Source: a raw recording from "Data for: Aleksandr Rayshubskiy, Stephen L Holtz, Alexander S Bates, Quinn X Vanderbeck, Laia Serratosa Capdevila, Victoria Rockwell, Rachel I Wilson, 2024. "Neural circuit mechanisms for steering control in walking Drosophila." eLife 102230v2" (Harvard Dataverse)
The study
The paper concerns neural control of steering in walking flies. This part of the deposit is volumetric two-photon calcium imaging of the central complex: 177 trials of 60.5 s from four experimental and four control flies.

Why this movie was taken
It is one trial of that collection (experimental fly 19, trial 1), apparently made to test the effect of activating P-EN1 neurons on E-PG compass neurons; it was not chosen for its content. Inferred from file labels: GCaMP6f (brighter when calcium rises) in E-PG neurons, the ATP-gated channel P2X2 in P-EN1 neurons, and a living fly tethered on a ball. Controls lack the P-EN1 driver. Top: green, GCaMP6f channel; magenta, red detector, source unknown. Bottom: green dF/F of the same field, black-red-yellow-white for 0 to 2.7; F is each pixel's 20th percentile. Inferred puffs (presumably ATP; dose and site unrecorded) at 5.0, 17.5, 28.6, 41.3 and 55.9 s. 250 frames, 0.242 s apart, each averaging 3 volumes of 16 planes, so depths overlap. Smoothed; no motion correction, so brain movement can alter dF/F. Neuropil unnamed; scale and orientation unknown; walking not shown.

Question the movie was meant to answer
Does the level or position of the green signal change over the trial, and is any change related in time to the puffs?

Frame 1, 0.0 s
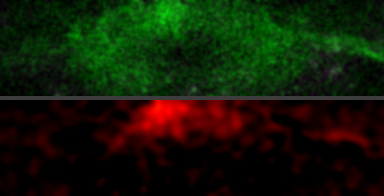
E-PG neurons are the fly's compass cells. In other work, each one occupies a wedge of the ring-shaped ellipsoid body, and ring inhibition together with local excitation confines their activity to a single "bump" whose position follows heading. E-PG axons drive P-EN neurons in the protocerebral bridge. P-EN1 cells combine that heading signal with turning velocity and project back to the ellipsoid body with an angular offset, pushing the bump around the ring as the fly turns. Here P-EN1 neurons carry P2X2, a cation channel that ATP opens, so a puff should depolarise them without a turn and test whether they can move or strengthen E-PG activity.

Before the first inferred puff at 5 s, the E-PG population already holds one localised patch of raised calcium. GCaMP6f outlines a broad arch around a dim centre, probably the ellipsoid body, and is brightest at one sector of the arch, where dF/F is moderately raised with a weaker shoulder on one side. Most of the remaining arch is near its own baseline, as expected of a compass bump. A thin lateral process, probably an E-PG neurite bundle, is also slightly raised. Overlapping depths and the cropped edge leave the bump's full extent uncertain.

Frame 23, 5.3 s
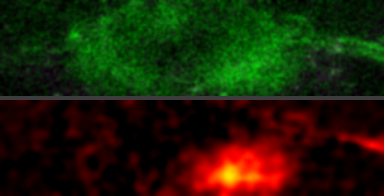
The E-PG bump is mobile before any stimulus, then reappears in a new sector in the first full frame after the first inferred puff. Raised calcium at the top of the ring strengthens and spreads to one flank by 0.5 s, peaking at a dF/F of about 1.6. It then weakens, appears faintly on the opposite flank by 2.4 s, and returns to the top and the first flank by 4.9 s. Turning, or drift of the ring network, could cause this, but walking is not shown.

By 5.3 s, the earlier sectors have fallen near baseline, while E-PG neurites on the lower opposite side rise from about 0.4 to 1.7 in a quarter of a second, similar to the peak at 0.5 s. GCaMP6f brightens there too while the ring holds its place, so brain movement is unlikely. ATP-driven P-EN1 cells probably excited this sector, and ring inhibition may have silenced its rival. Because the bump was already wandering and had been as strong unprompted, this single shift could be coincidental; repeated puffs and controls must decide. The lateral process is slightly raised along the nearer of two parallel strands.

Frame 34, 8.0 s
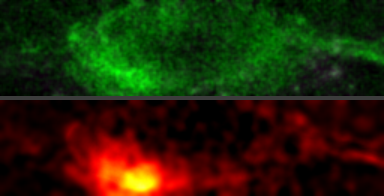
The E-PG bump surges in the sector it had just entered, holds there for about a second, then gives way to the opposite lower flank. By 5.8 s, dF/F exceeds the 2.7 display limit; GCaMP6f brightness in the same sector implies a true peak near 4. The rest of the ring darkens, fitting strong ring inhibition. A looped neurite at that flank and one strand of the lateral process brighten and fade with the sector, which supports a real calcium response there.

The sector falls from 7.0 s, is still near 1.5 at 7.5 s with the opposite flank quiet, and drops to about 0.7 by 7.8 s. In that single frame the opposite lower flank jumps to nearly 2, and by 8.0 s it holds about 2 while the first sector is near baseline. GCaMP6f decays over hundreds of milliseconds, so firing probably stopped abruptly. The surge fits P-EN1 drive after the puff. The later relocation could reflect that drive waning, continued P-EN1 rotation, or a turn. Cropping and volume averaging leave a jump and a rapid sweep indistinguishable.

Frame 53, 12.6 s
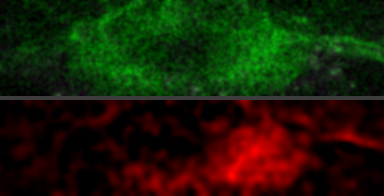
The E-PG bump loses its post-puff strength but keeps moving around the ring. The bright sector at the 8.0 s flank falls from a dF/F of about 2 to below 1 by 8.7 s, as weak activity spreads along the lower ring, and by 9.5 s a faint bump sits on the opposite flank. By 10.2 s that flank is dark and the first flank and top are raised. Activity stays there until about 11.2 s, spans both flanks at 11.9 s, and consolidates at 12.6 s, near 1, in the flank that surged after the puff.

The path is ambiguous. If the bump went over the top between 9.5 and 10.2 s, it completed one same-direction circuit from surge flank to surge flank in about 3 s; if it went back through the lower ring, it rocked between the flanks. Activity was too weak in between to tell. The two patches at 11.9 s could be competing bumps, or a moving bump trailing slow GCaMP6f decay.

The bump's return to the surge sector with no new puff weakens the case that ATP set its position. The transient strength is the better candidate effect, probably fading as P-EN1 drive waned; a slower turn could also weaken the bump.

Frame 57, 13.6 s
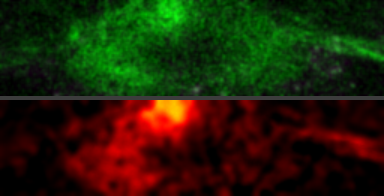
The E-PG bump leaves the surge flank and re-forms on the other side of the ring, then concentrates at the top, all within about a second. The surge flank fades through 12.9 s, and by 13.1 s both flanks are only weakly active, with little signal bridging them. The opposite flank and the top then rise together at 13.4 s, and by 13.6 s the top leads at a dF/F of roughly 1.6, with GCaMP6f brightening there too. This handover fits one sector losing excitation as a rival wins the inhibitory competition, though a rapid turn could sweep the bump too fast to resolve.

The last puff was over 8 s ago, so E-PG cells can strengthen sharply without a new one. That weakens my earlier argument that strength marks the ATP effect; only the larger surge above 2.7 still stands out. The lateral process is raised again, but nearer its other strand than the one that followed the surge flank, so its strands may carry signals from different sectors.

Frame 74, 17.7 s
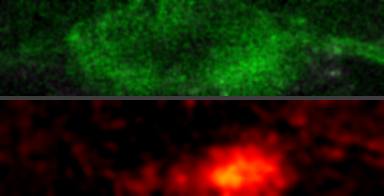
The E-PG bump parks at the top of the ring for about two seconds, moves to the non-surge flank and fades there, then appears on the surge flank in the first full frame after the second inferred puff. At the top, dF/F eases from roughly 1.6 to 1 between 13.6 and 15.1 s and then holds, as expected of a bump sustained by local excitation. By 16.3 s it has moved to the non-surge flank; at 17.0 s that flank is weak, at 17.3 s it still leads slightly, and in the frame spanning the puff both flanks are near 0.4. By 17.7 s the surge flank is at about 1.4, with a faint tail along the lower ring, and the non-surge flank is at baseline.

The tail favours a sweep through the lower ring. The bump was already fading on its old sector before 17.5 s, so the puff did not start that decline, but the steep rise on the surge flank follows it, as expected if P-EN1 drive recruited a weakly held ring. Following both puffs, the same flank is active, but it was also visited at 12.6 s unprompted. The lateral process is still weak in this frame.

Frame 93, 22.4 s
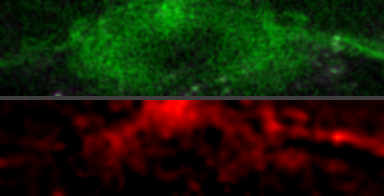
The second surge makes ATP-driven P-EN1 excitation of E-PG cells more convincing: within half a second of the 17.5 s puff, the bump again exceeds the 2.7 display limit in the same flank. It stays saturated there from 18.0 to about 19.5 s while the rest of the ring falls quiet, as expected if the favoured sector recruits strong inhibition; GCaMP6f brightness implies a peak near 4, like the first surge. The looped neurite and the same lateral strand brighten alongside it, again linking them to this flank.

The surge then wanes over about a second, too slowly for GCaMP6f decay alone, so E-PG firing probably declined as P-EN1 drive faded. The fall is not smooth: at 20.7 s the flank dips below 1 while a weak patch shows across the lower ring, then it rebounds in place to about 1.8 by 21.1 s, as if a rival briefly competed and lost. By 21.6 s only weak activity remains on both flanks, and by 22.4 s a bump of about 1 has formed at the top, though slight brain movement makes fine detail there unreliable. The repeated site could mean ATP reached the same P-EN1 subset; coincident turning remains possible.

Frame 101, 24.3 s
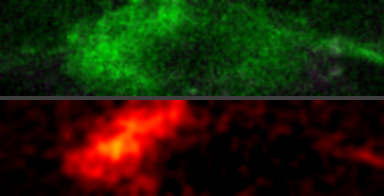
The E-PG bump first strengthens at the top of the ring, then travels into the non-surge flank, with no new puff. After staying near a dF/F of 1 until 22.6 s, the top rises to about 1.7 by 23.1 s while the surge side falls quiet, as expected if local excitation and ring inhibition sharpen one winning sector. Activity then extends down the flank from 23.3 s. The top dips at 23.6 s and recovers by 24.1 s, which is probably a real fluctuation, since the brain barely moves. By 24.3 s the peak sits on the flank at about 1.5, with GCaMP6f brightening there too.

The unbroken band linking top and flank favours a bump sliding through neighbouring sectors over a jump, although the trailing part may be residual calcium. Its direction matches the move from top to this flank before the second puff. Almost seven seconds after the puff, a turn or network drift probably drives this more than ATP. The lateral process stays raised beside the top bump and fades as it leaves, so it does not report the surge flank alone.

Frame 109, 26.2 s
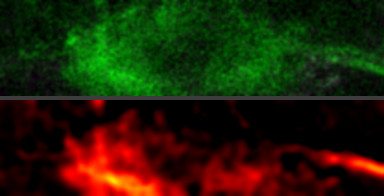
The E-PG bump completes its move into the non-surge flank and intensifies there, then weakens and broadens, all before the third puff. By 24.5 s activity has condensed onto that flank as the top falls away, and by 25.0 s it peaks a little above 2 and reaches down the lower flank while the rest of the ring is quiet. Local excitation and ring inhibition could produce this sharpening without ATP, so only saturation above 2.7 still distinguishes the post-puff surges.

The advance then stalls. By 25.3 s the top is active again and the flank has dropped, suggesting a brief backward drift, perhaps a small turn, and activity fades to about 1.2 by 26.0 s. At 26.2 s the lower edge and, weakly, the surge flank appear raised, which could be the bump resuming its sweep through the lower ring. The lateral process has visibly shifted, however, so brain movement probably explains much of its brightening and may contribute to the sharp lower streak.

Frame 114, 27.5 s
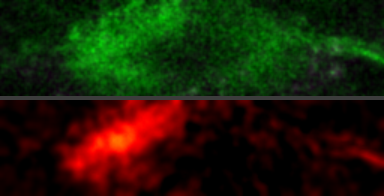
The E-PG bump reverses: having reached the lower edge of the non-surge flank, it retreats along that flank toward the top of the ring. Activity peaks near the lower edge at 26.5 s, at a dF/F of about 2, with weak activity on the surge flank. By 27.0 s the surge flank has quieted and a band is climbing toward the top, and by 27.5 s the bump spans upper flank and top, peaking near 1.2.

The continuous band favours a slide through neighbouring sectors, perhaps driven by a turn the other way. The brain also shifts back, which probably exaggerates the movement, but GCaMP6f brightens at the top of the ring as the lower flank dims, so activity probably redistributed too. My suggestion at 26.2 s that the bump was resuming its sweep now looks wrong.

About a second before the third puff, the bump is well away from the surge flank, so a return there would be informative.

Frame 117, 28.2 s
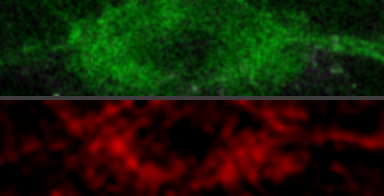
The E-PG bump loses its single peak just before the third puff, leaving weak activity split between the two flanks. From about 1.2 at 27.5 s, dF/F along the top and non-surge flank falls below 1 by 27.7 s, while the surge flank stays quiet. By 27.9 s the top has dimmed and the surge flank has begun to rise, and by 28.2 s both flanks sit near 0.6, with patchy activity along the lower ring. GCaMP6f also evens out between the flanks, so some redistribution is probably real, although thin streaks along the ring's outer edge suggest brain movement adds to it.

Similar two-sided states preceded earlier handovers, so one sector may be losing excitation before a rival wins, or residual calcium may overlap a fast sweep. Because the surge flank woke before 28.6 s, its later dominance would not by itself show that ATP chose the site, making this a weaker test than I suggested at 27.5 s.

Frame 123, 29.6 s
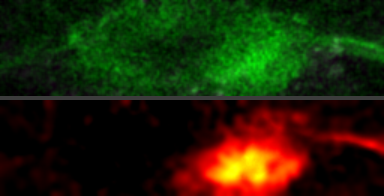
The E-PG network resolves its two-sided state in favour of the surge flank, which strengthens across the third inferred puff. That flank already led slightly at 28.4 s, so the selection began before ATP. The steep growth came afterwards, from a dF/F of about 0.8 at 28.7 s to about 1.7 by 29.2 s, while the opposite flank and top fell near baseline, as expected when one sector recruits ring inhibition. Growth then slowed near 1.8 but spread along the flank until 29.6 s, probably as more E-PG wedges joined. GCaMP6f brightens in the same place, and the lateral process rises too, again linking it to this flank.

A third post-puff return to the same flank favours P-EN1 drive amplifying E-PG cells there. But one second after the puff it has not passed 2.7, as the first two surges had, and it only approaches the unprompted peak at 25.0 s, so the size of this response alone does not identify ATP as the cause.

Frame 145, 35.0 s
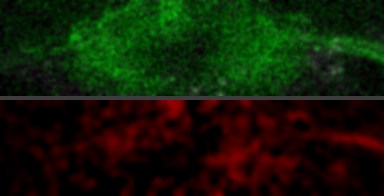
The third surge peaks at about 2.1 at 29.9 s without passing the 2.7 limit, and the E-PG bump then lingers on the surge flank before dispersing. Its dF/F falls to near 1.3 at 30.6 s and 0.9 by 31.3 s. That is slower than GCaMP6f decay alone, so E-PG firing probably tapered as ATP cleared and P-EN1 drive faded. The bump then rebounds to about 1.4 by 31.9 s on the upper flank, reaching toward the top, and slips back. It persists between about 0.7 and 1 until about 34 s, as expected if local excitation sustains a sector once the extra drive is gone.

Its centre thus wavers up and down the flank, and at 34.0 s activity again occupies the upper flank and extends to the top. Such excursions follow the usual circuit direction, perhaps through small turns, but the first did not carry on round the ring. By 35.0 s only patchy activity near 0.5 remains on both flanks and at the top, resembling the states before earlier handovers. The lateral process stays raised but fades too.

The three surges share a site but differ in peak and duration, so P-EN1 drive probably adds to whatever state the ring is in.

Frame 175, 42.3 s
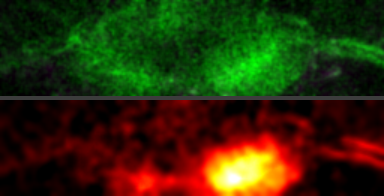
Within about a second of the fourth inferred puff, at 41.3 s, the E-PG bump surges on the familiar flank, from a sector that was near baseline just before. At 41.1 s activity, near 1, spans the top and the non-surge flank, and the top reaches about 1.5 by 41.5 s; by 42.3 s dF/F reaches about 2.7 on the lower surge flank, GCaMP6f brightens there, and the old sectors fall. Unlike the third puff, this flank had no lead beforehand, so P-EN1 drive probably redirected the bump as well as strengthened it. A coincident turn remains possible.

A weaker patch and bridge along the lower ring could be a trail of slow GCaMP6f decay or a losing rival; the route is unresolved. The lateral process shows two parallel strands, both raised, as if the neurite serving the new sector joins one still signalling from the old.

Before the puff, activity re-formed on the surge flank by 35.5 s, so the 34 s move did not continue the circuit as I suggested. It stayed there until about 38 s, reached the lower non-surge flank by 38.6 s and spread upward, opposite to the usual direction, with a brief weak return of the surge flank near 40.4 s.

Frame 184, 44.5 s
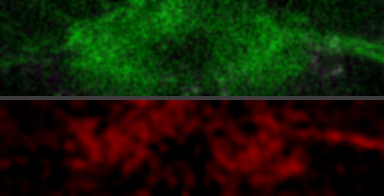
The fourth surge wanes over about two seconds, and the E-PG bump slides up the surge flank as it weakens. The lower-ring patch is almost gone by 42.8 s, consistent with a decaying trail or a suppressed rival, while the surge flank falls from a dF/F of about 2.7 to just under 2 by 43.0 s. Its centre then climbs from the lower edge to mid-flank by 44.2 s, near 1. This gradual fade probably reflects declining P-EN1 drive, and the climb follows the usual circuit direction, perhaps through residual P-EN1 rotation or a turn.

The decline is uneven: at 43.2 s the flank roughly halves in one frame while the opposite flank and top flicker up, then it partly recovers. Brain movement or brief competition could cause this. By 44.5 s a similar two-sided state returns, near 0.5, with GCaMP6f brighter on the non-surge flank. It could precede a handover, but may prove as brief as the earlier dip.

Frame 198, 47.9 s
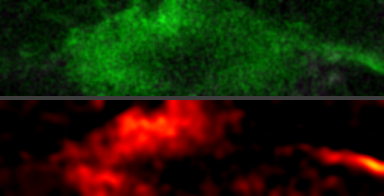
The two-sided state after the fourth surge does resolve into a handover: the E-PG bump re-forms at the top of the ring and extends onto the non-surge flank, with no new puff. Activity stays weak at 44.9 s; at 45.4 to 45.7 s both lower flanks briefly rise, the surge flank to about 1, and then the top climbs to a dF/F of about 1.3 by 46.2 s as the surge flank fades. A band reaches down the non-surge flank by 46.7 s. The top and upper flank hold between about 1 and 1.3 through 47.9 s, as expected if local excitation sustains the winning sector and ring inhibition quiets its rival.

The brief rise on the surge flank before the top won favours competing sectors over a single sliding bump, though the diffuse interval leaves the route open. More than four seconds after the puff, a turn or network drift is a likelier cause than ATP. Brain movement probably exaggerates the paired lower-flank rise and creates much of the later lower patch. It also accounts for most of the lateral process's apparent brightening at 47.4 to 47.9 s, because the process has shifted into dim background while its own GCaMP6f has hardly changed.

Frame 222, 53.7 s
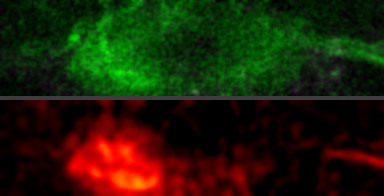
The E-PG bump strengthens at the top of the ring, then slides down the non-surge flank to its lower edge, all before the fifth puff. The top exceeds a dF/F of 2 by 48.8 s, dips near 1.4 at 49.8 s, and touches the 2.7 limit at 50.8 s. GCaMP6f brightens there too, supporting a real calcium rise, and the dip remains when brain movement is allowed for.

By 51.8 s a continuous strong band links top and flank, and by 52.2 s the bump peaks on the flank near 2.4 as the top falls, favouring a slide through neighbouring sectors in the usual direction. Activity briefly reaches back toward the top around 53.1 s, then the top goes quiet and the bump weakens to about 1.4 as it reaches the lower flank at 53.7 s, with faint activity along the lower ring. The lateral process, brightest in the strand that follows the top, fades as the bump leaves, as at 24.3 s.

More than nine seconds after the last puff, a turn or network drift is the likelier driver. Reaching the display limit therefore no longer distinguishes post-puff surges, as I claimed, but size still separates the first two: they were far broader, and GCaMP6f brightness puts them near 4, against about 2.5 here. The third and fourth surges rest on timing and site.

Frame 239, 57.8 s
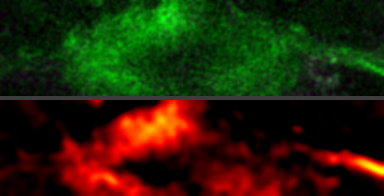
The fifth puff, at 55.9 s, is followed by a weak version of the familiar response: the E-PG bump moves off the non-surge flank and activity appears on the lower surge flank, but no strong surge develops. Before the puff, activity slips from the non-surge flank into a weak band along the lower ring by 53.9 s and faintly onto the surge flank by 54.2 s, as if completing the usual sweep. It then reverses to the non-surge flank by 55.2 s, near a dF/F of 1.2, and spreads upward while weakening.

Just before the puff the surge flank is at baseline and the bump is near 1. By 56.6 s, two frames after the puff, the surge flank reaches about 1.2, level with a patch on the lower non-surge side, while the upper flank fades. The brain hardly moves then, so the change is real. The two patches share the lower ring for about a second, with the surge flank near 0.9, and then the top takes over, leading at about 1.7 by 57.8 s with GCaMP6f brightening there. The shifted ring and lateral process suggest brain movement inflates the late paired streaks and the process's brightness.

Less ATP may have reached P-EN1 cells, P2X2 or P-EN1 output may have weakened with repetition, or a rival input may have prevailed. The puff's site looks repeatable, but its power to capture the bump does not.

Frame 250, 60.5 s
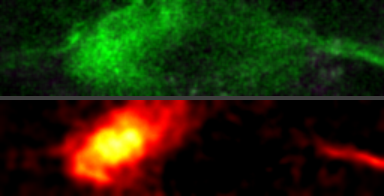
The E-PG bump strengthens at the top of the ring, then slides into the non-surge flank as the trial ends. Weak activity on the surge flank and lower ring disappears by 58.8 s, while the top climbs from a dF/F of about 1.7 to near 2.7 at 59.3 s, as expected when one sector recruits ring inhibition. The peak then moves down a continuous band to mid-flank by 60.5 s, still above 2, with GCaMP6f brightening there as the top fades. This repeats the usual direction, most like the move around 51 s.

The peak comes over three seconds after the fifth puff, away from the surge flank, so a turn or network drift is likelier than delayed P-EN1 drive. The lateral process's own GCaMP6f is brightest while the top is strongest and falls as the bump leaves; its apparent dimming near 59.3 s only reflects the brain settling back into place.

Four of five puffs preceded a clear surge on one flank, and the fifth a weak rise there. That supports P-EN1 excitation of E-PG cells at a repeatable site. Unprompted peaks here match or exceed the third surge and about equal the fourth, though not the first two, so controls and walking data remain essential.

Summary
E-PG neurons form a ring-shaped compass network. In other work, local excitation and inhibition maintain one activity bump, and P-EN cells, which excite E-PG cells at an angular offset, help rotate it (PMC5440168). Here the E-PG bump moved throughout, starting at the top of the ring before any puff (0.0 s). Clear surges followed four puffs on one flank: well above dF/F 2.7 from 5.8 s and from 18.0 s (GCaMP6f brightness implies about 4), about 2.1 at 29.9 s and about 2.7 at 42.3 s. A weak rise to about 1.2 followed the fifth (56.6 s). That flank led slightly before the third puff only.

Each surge waned over seconds, probably as P-EN1 drive faded, sometimes with dips and rebounds (20.7–21.1 s). Weak or two-sided states often preceded relocation (44.5 s). Without a new puff, the bump reached 2 on the other flank at 25.0 s, reversed by 27.5 s, and reached about 2.5 to 2.7 at the top at 50.8 and 59.3 s. It ended strong on the non-surge flank (60.5 s).

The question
Yes for change, and probably for timing. E-PG calcium changed clearly in level and position. Activity on the surge flank rose after all five inferred puffs, and moving the puff times through the trial matched the average rise at under 1% of offsets. At the first, second and fourth puffs that flank was near baseline or tied with its rival just before, so the bump was probably redirected as well as strengthened. The third puff more plausibly amplified a choice already made, and the fifth captured the bump only weakly. The first two surges exceeded every unprompted peak; the others did not, so they rest on timing and site. In three other experimental trials, all eleven puffs were followed by a surge at a repeated site within each trial. In one control trial seven puffs changed nothing measurable, but it showed no bump either, so it excludes little. P-EN1 causation still needs verified puff times, walking data and controls with a visible bump.

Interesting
1. Weak activity on both flanks preceded several relocations (13.1, 28.2, 44.5 s). It could mark rival sectors competing under ring inhibition, or slow GCaMP6f decay during a fast sweep. Confidence is moderate that the state is real, low about its cause. Faster, motion-corrected imaging of identified wedges, with inhibition perturbed, could separate these.

2. The bump repeatedly slid from the top to the non-surge flank without a nearby puff (23–25, about 51, 59–60 s). This could reflect biased turning or asymmetric P-EN drive. Confidence is high in the path, low in the cause. Aligning bump position with ball rotation, including in darkness, and comparing flies would test it.

3. The lateral process has two parallel strands: one brightened with surges (5.8–7.0, 18.2–19.9 s), the other with a strong top bump (48.8, 50.8, 59.3 s). They are probably neurites of E-PG cells from different wedges, perhaps heading for the gall. Confidence is moderate in the pairing; brain movement produced other apparent brightening (47.9 s). Single-cell labelling and motion-corrected imaging with a calcium-insensitive marker would test it.

